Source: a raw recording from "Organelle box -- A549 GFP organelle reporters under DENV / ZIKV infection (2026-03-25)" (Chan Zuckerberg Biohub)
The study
Live A549 human lung adenocarcinoma cells, each well carrying one GFP-tagged organelle marker (NPM1, H2BC21, ACTB, SLC3A2 or G3BP1), were imaged in 3D every 6 h on a spinning-disk confocal in two uninfected wells, a dengue-infected well and a Zika-infected well.

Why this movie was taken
It is one of 9 fields from dengue well C2 with the chromatin marker H2BC21; the same marker was filmed with Zika (D2, 9 fields) and without virus (A2 and B2, 16 fields). The field was not chosen for what it shows and may be uneventful. Left: GFP-H2BC21, maximum projection that may not span the cells' whole depth, gamma 0.7, brightest parts can saturate. Right: label-free phase, one plane, same field. 0.353 µm per pixel. Four frames, at 0, 6, 12 and 18 h after the first; filming began a few hours after virus was added, dose not given. No channel shows which cells are infected. Cells can move, divide or detach unseen between frames. Bleaching, drift and focus are uncorrected; fields of one well may overlap and are not independent replicates.

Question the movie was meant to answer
Do chromatin, nuclear shape, cell number or cell appearance change over 18 h in a dengue-infected well, and does any change differ from uninfected wells?

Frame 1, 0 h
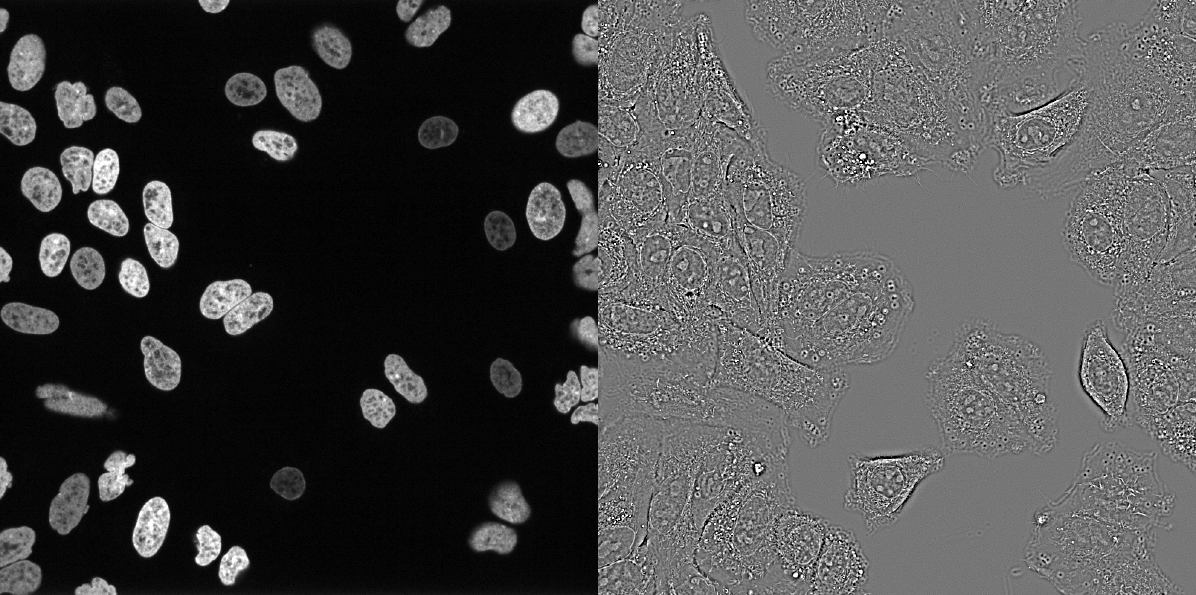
These A549 cells are lung adenocarcinoma cells growing as flat epithelial islands around open substrate, and their GFP-H2BC21, a core histone H2B, packages DNA into nucleosomes and so reports where chromatin lies and how dense it is. Dengue is an RNA virus that replicates in the cytoplasm on remodelled ER membranes, so any nuclear effect would be largely indirect, although in other work its capsid enters nuclei and binds histones, and NS5 also enters nuclei. The experiment asks whether infection alters chromatin, nuclear form, or cell survival and division.

The population now looks mostly interphase: nuclei are smooth ovals with mottled chromatin, fine bright foci and histone-poor holes, the larger ones probably nucleoli, and I see no clear condensed mitotic chromosomes. Marker level differs severalfold between cells, probably from unequal expression, with DNA content and depth contributing. Several nuclei are lobed or budded, and one is elongated and blurred, perhaps tilted or out of the sharpest plane. Such irregularity is common in aneuploid cancer lines, so only uninfected wells can tell whether it is excessive. Most cells are well spread with granular, vesicle-rich cytoplasm; a few are compact with sharp phase edges, but widespread rounding or nuclear fragmentation is absent. This is an early post-exposure baseline, in which infected cells cannot be identified.

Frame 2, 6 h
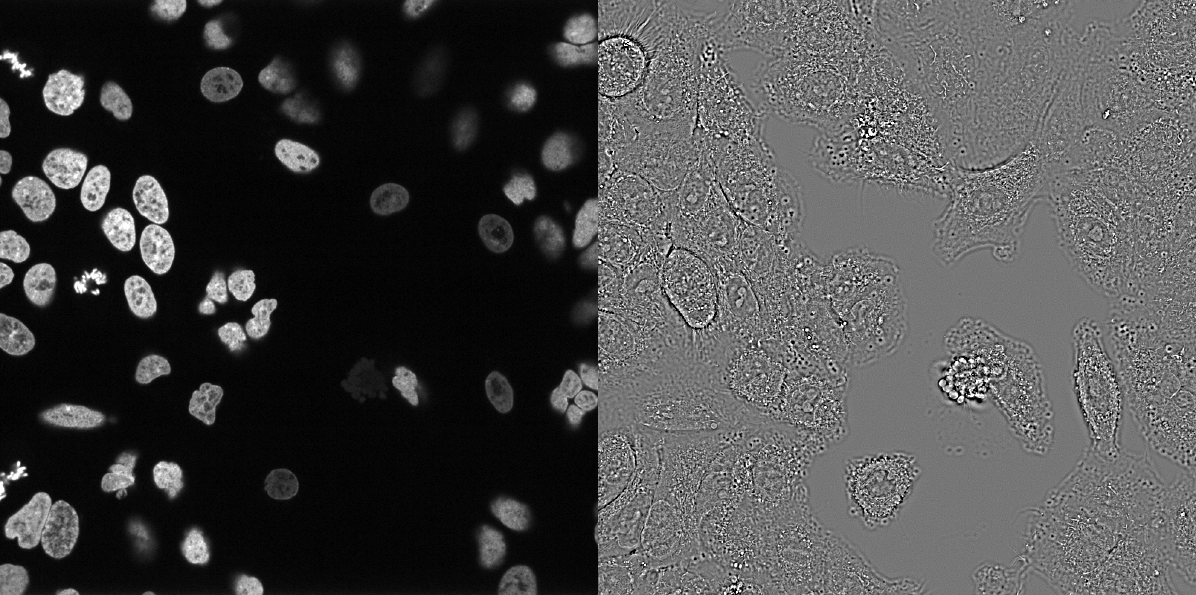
The population is cycling through mitosis while at least one cell has probably died. Three sets of H2B-marked chromosomes are now compacted into bright, separate bodies, all inside the large dense island. One forms an open ring, consistent with prometaphase, in a cell that has pulled in to a sharp-edged oval; another is a narrow bar, perhaps a metaphase plate seen from the side, in a fully rounded cell still tethered by retraction fibres. The third is cut off by the border of the view. Chromosome condensation and rounding show that these cells still enter division, though their infection status is unknown.

The paired nuclei at the island border have been replaced by about four or five smaller, irregular bodies with interphase-like texture. Their combined H2B signal about equals that of the original pair, so chromatin was shared out rather than lost. Recent division is likely, possibly with missegregation and a micronucleus, but nuclear fragmentation without division cannot be excluded across a 6 h gap.

In the isolated two-nucleus patch, one nucleus has given way to faint, diffuse H2B, about a tenth of its earlier signal, beneath a tightly blebbed cell, suggesting apoptosis-like death with chromatin breakdown or histone loss. Its neighbour remains attached, with a smaller, irregular nucleus. One death does not implicate dengue, and the blurred nuclei elsewhere are probably out of focus.

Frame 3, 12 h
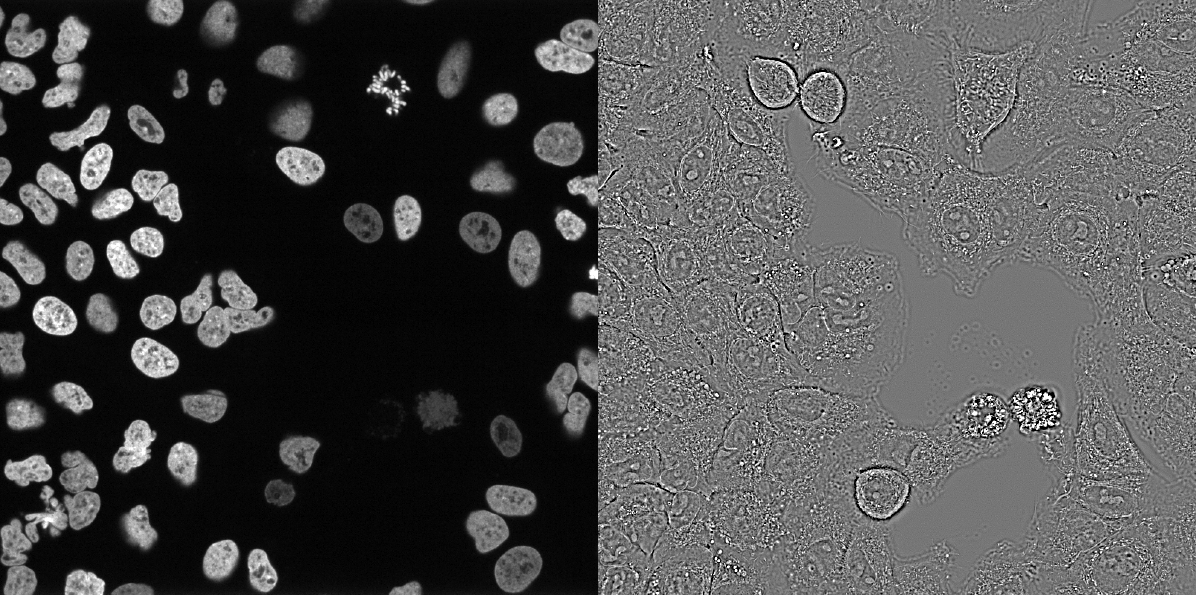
The population keeps growing, and division outpaces the death visible here. None of the three mitotic figures persists unchanged, nuclei are now more crowded on that side, and cells have spread to narrow the open substrate. Two rounded cells joined at a narrow contact each hold a small, compact H2B body, consistent with daughters finishing cytokinesis; both are faintly marked, like the dim interphase nucleus that lay nearby and was probably their parent. Another cell's chromosomes form a prometaphase-like ring.

The isolated patch has now lost its second cell: both are tightly blebbed, the earlier one has almost no H2B left and its neighbour only a ragged haze, about a quarter of its original signal. Losing histone without dense pyknotic fragments hints at nuclear breakdown and leakage, perhaps secondary necrosis after apoptosis. A retracted, vesicle-rich cell at the border of the view holds a very bright, condensed body and could be mitotic or dying.

The border fragments persist as larger, smoother nuclear lobes, apparently within one spread cell and with no loss of total H2B, so apoptosis is now less likely than multinucleation after faulty mitosis. Near an earlier mitotic figure, branched, uneven chromatin suggests another abnormal division or nuclear fragmentation. A dim-nucleus cell has rounded without condensed chromosomes while its nucleus shrank by about a fifth, so early mitosis, detachment or the start of death all fit. None of this is specific to dengue.

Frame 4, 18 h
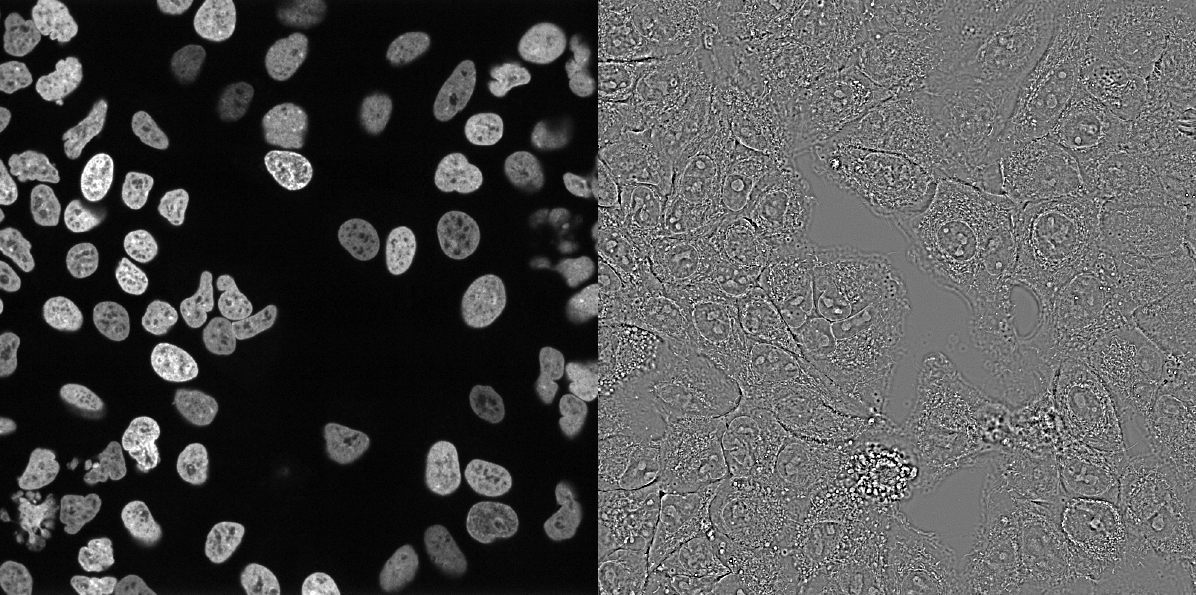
Division continues here, but a third cell has died. The two compact daughters re-formed larger oval interphase nuclei as their cells flattened and separated, so cytokinesis probably ended normally; the prometaphase-like ring has gone, probably leaving two of the smooth nuclei nearby. The dim-nucleus cell that had rounded did not complete a division: it is now blebbed with almost no H2B, like the isolated pair. It may already have been dying when it rounded, or have died on entering mitosis. The pair's remains are collapsed debris as spreading cells narrow the gaps.

The four-lobed cell has stayed attached and kept its total H2B, supporting multinucleation over apoptosis. Near the opposite edge, a cluster of small, dim H2B bodies lies in a broad, flat cell without blebs, which favours micronucleation over apoptotic fragmentation. The ragged chromatin in the crowded corner is no brighter than interphase nuclei, and the cells there stay flat, so a badly segregated mitosis is more likely than pyknosis, though breakdown is not excluded. Histone-poor holes still average about three per nucleus, no more than at the start, so there is no sign of general nucleolar rearrangement.

Most nuclei still look like ordinary interphase, with no population-wide collapse. Linking these deaths or irregular nuclei to dengue needs infection labelling and rates from uninfected wells.

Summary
GFP-H2BC21 is built into nucleosomes, so it reports chromatin through the cell cycle and into death, while phase shows spreading, rounding and blebbing. At 0 h nearly all these A549 nuclei were in interphase, some already lobed, in islands separated by open substrate. By 6 h three sets of chromosomes had condensed. At 12 h another prometaphase-like ring and a pair of compact daughters showed continued division, and by 18 h those daughters had re-formed interphase nuclei. Visible nuclei rose from roughly 55 to 80 and open substrate shrank from about 22% to under 5% of the field, through division, spreading and probably immigration. Three cells clearly died: one of an isolated pair by 6 h, its neighbour by 12 h, and a compact, dim-nucleus cell that rounded at 12 h and was blebbed at 18 h. Each had lost almost all H2B signal by 18 h. A border cell acquired several nuclear lobes between 0 and 6 h and kept them to 18 h.

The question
The movie answers this partly. Cell number and coverage rose from 0 to 18 h, so exposure to dengue did not stop population growth here. Chromatin changed in individual cells through mitosis (6 and 12 h), loss of H2B during death (6 to 18 h) and irregular or fragmented nuclei (6 to 18 h). Most nuclei kept ordinary interphase form, with no population-wide condensation or collapse and no lasting change in histone-poor holes; the softer texture at 6 h also appears in uninfected fields, so focus is the likely cause. Four uninfected fields show no clear contrast: by the same automated count nuclei rose 1.6- to 1.8-fold against 1.7-fold here, and mitotic figures, lobed or clustered nuclei and occasional blebbed cells occur there too. This is too few fields, from single wells and at different starting densities, to exclude a modest effect on death or nuclear shape, and infected cells are unmarked.

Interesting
1. The three dying cells lost H2B without forming dense pyknotic bodies at any time sampled. This could mean nuclear rupture and histone leakage, or apoptosis whose condensed stage fell between frames. Two blebbed cells in uninfected fields kept about four-fifths of their H2B over 12 to 18 h, but a small blebbed corpse there had almost none, so H2B loss is not unique to the dengue well. The loss is clear, the mechanism uncertain. Imaging every few minutes with caspase-3/7 and membrane-permeability dyes, plus caspase inhibition, would separate these.

2. All three clear deaths struck cells that began apart from the large islands, while another compact, isolated cell survived. Poor neighbour contact may reduce survival, or weakly attached cells may already have been failing. Confidence is low with so few cells. Sparse and dense plating, with and without virus and with a viral antigen stain, would test it.

3. The border cell seemed to hold two nuclei at 0 h and about four lobes later, with total H2B roughly unchanged or slightly higher. A binucleate cell may have divided its replicated chromatin and failed cytokinesis, perhaps on a multipolar spindle; in human bronchial epithelial and mesothelial cells, binucleate cells divide in bipolar or multipolar fashion and often fail cytokinesis again after asbestos exposure (PMC5355243). Persistence makes apoptosis unlikely, but the division was unseen and cell boundaries are unclear. Tubulin, centrosome and membrane labels with faster imaging, in infected and control wells, would test it.

